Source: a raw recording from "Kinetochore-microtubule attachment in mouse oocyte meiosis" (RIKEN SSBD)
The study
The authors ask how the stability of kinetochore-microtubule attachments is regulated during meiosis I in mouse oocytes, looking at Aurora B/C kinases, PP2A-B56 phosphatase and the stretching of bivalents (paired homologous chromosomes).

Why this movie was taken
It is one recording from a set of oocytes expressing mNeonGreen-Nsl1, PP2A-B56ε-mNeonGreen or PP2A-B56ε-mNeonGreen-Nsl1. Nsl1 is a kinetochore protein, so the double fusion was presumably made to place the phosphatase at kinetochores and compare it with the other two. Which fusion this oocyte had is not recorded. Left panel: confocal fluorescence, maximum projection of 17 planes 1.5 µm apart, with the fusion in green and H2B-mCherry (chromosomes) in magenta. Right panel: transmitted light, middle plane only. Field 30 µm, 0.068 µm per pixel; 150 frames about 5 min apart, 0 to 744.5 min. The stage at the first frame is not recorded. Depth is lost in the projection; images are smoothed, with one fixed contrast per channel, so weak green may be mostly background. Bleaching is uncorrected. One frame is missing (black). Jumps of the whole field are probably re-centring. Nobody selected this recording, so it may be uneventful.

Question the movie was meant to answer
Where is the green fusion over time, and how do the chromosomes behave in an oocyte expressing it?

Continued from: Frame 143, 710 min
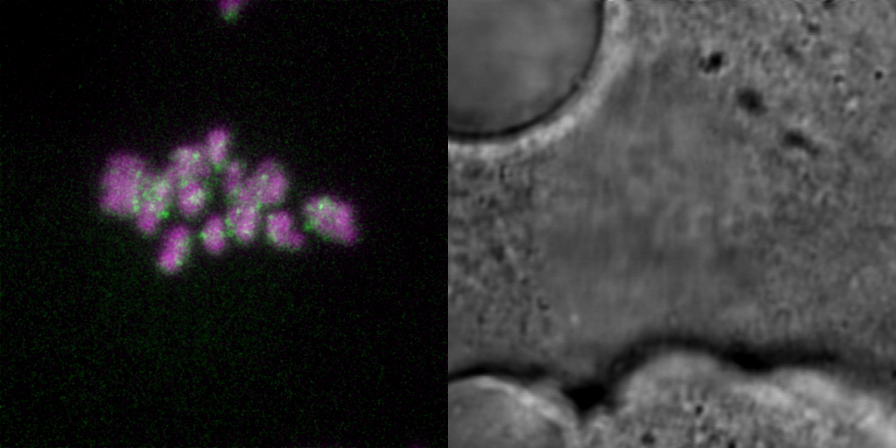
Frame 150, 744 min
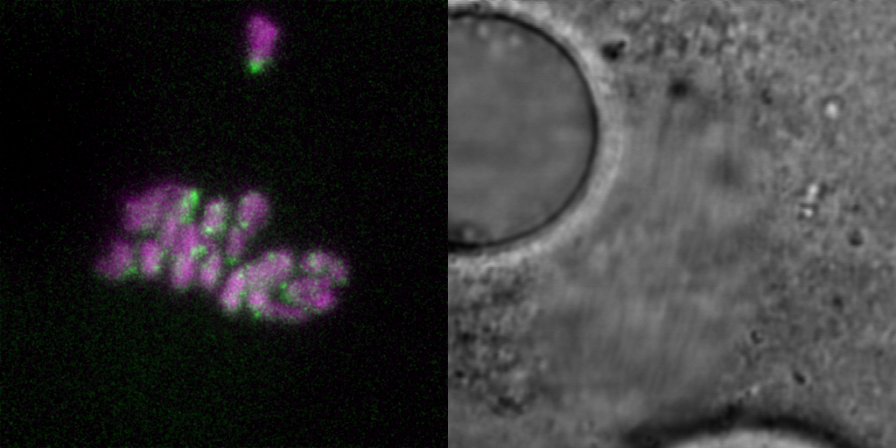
The meiosis II spindle reorganizes its loose chromosomes but never fully levels them, so the movie ends about 6½ h after anaphase I began in an imperfect, metaphase II-like state. Between 720 and 740 min the staggered chromosomes sort into two rows of short rods around a narrow gap, many with fusion foci facing it and arms outward. A ring-shaped plate seen at a tilt would look like this, its near and far sides forming the rows; anaphase II is unlikely, because kinetochores would then lead away from the gap. The edge chromosome joins its neighbours by 740 min, yet by 744 min the band is two offset groups. Microtubule-driven adjustment and spindle tilt probably both contribute.

The distant chromosome stays about 12 µm away, its bright kinetochore facing the band. Striations run toward it, so it may be held near or behind a pole.

The fusion remains at kinetochores with no new midzone, consistent with cytostatic arrest. This oocyte thus completed meiosis I while carrying it, but whether the fusion caused the misalignment needs comparison with the other fusions.

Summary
A mouse oocyte separates homologous chromosomes on a spindle built without centrosomes, then halts in meiosis II. This oocyte began in prophase I, and its nucleus broke down at 20 to 25 min. The bivalents condensed and spread into a ring by 160 min, most kinetochores facing inward, probably on a microtubule ball. From about 170 min they reshaped along a common axis, presumably as poles formed and pulled homologous kinetochores apart. Congression was slow and uneven: some bivalents drifted poleward, but several reoriented or returned, so attachments remained correctable. Anaphase I began between 345 and 355 min with two bivalents still off the plate. The cell then cleaved asymmetrically, apparently extruding a polar body, though abscission was not shown. Its chromosomes stayed condensed, separated into single chromosomes by about 485 min, lay across a probable spindle from about 525 min and formed an uneven plate by 610 min. That plate loosened, and at 744 min one chromosome was still about 12 µm away, without anaphase II.

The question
The movie answers partly. The fusion begins as faint foci at centromeres (0 min), sharpens before nuclear breakdown, briefly seems to coat chromatin around 30 min, then persists at kinetochores through 160, 260 and 744 min, whether or not chromosomes are aligned. Faint patches also mark one presumed spindle pole from 250 min and both from 315 to 345 min. From 360 to 420 min it occupies the anaphase I midzone and midbody, and a probable midbody remnant keeps it until it leaves view near 680 min. Chromosome behaviour is clear in outline: bivalents individualize, reorient and segregate, but align incompletely in both divisions. Projection and tilt obscure individual attachments and chromosome counts. The construct is unrecorded and no identified control is available, so the movie cannot say whether the fusion stabilizes attachments or causes misalignment.

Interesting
1. The fusion moves onto the midzone within minutes of anaphase I onset (360 to 420 min). This favours a B56ε-containing protein, with moderate confidence; the localization itself is clear. In human cells B56ε is proposed to bind centromeres through Sgo2 (PMC6398977), so foci often lying just outside the chromatin edge could also hint at Nsl1, making the double fusion possible but unproven. A sister recording (L12) also shows a midzone signal, whereas another (L2) shows no band between its separating sets; their constructs are equally unrecorded, and contrast and frame interval differ. Compare all three fusions under matched imaging, then deplete KIF4A or mutate B56ε's motif-binding pocket.

2. Anaphase I starts with two bivalents off the plate, and misalignment recurs in meiosis II. Extra phosphatase could weaken checkpoint signalling, but oocytes can tolerate rare misaligned bivalents (PMC3898714). The timing is fairly certain, the cause unknown. Image Mad2 at kinetochores alongside controls, and count kinetochores in chromosome spreads; the meiosis II outlier was not traced to either bivalent.

3. At 510 and 515 min an H2B-mCherry thread without fusion runs about 5 µm from the midbody shell toward the other chromosome set. It may be a chromatin bridge from unresolved DNA or cohesin, with low confidence because it was lost from view by 520 min and overlap is possible. Use finer z-stacks, DNA staining and partial topoisomerase II or separase inhibition, which should make such threads more frequent.

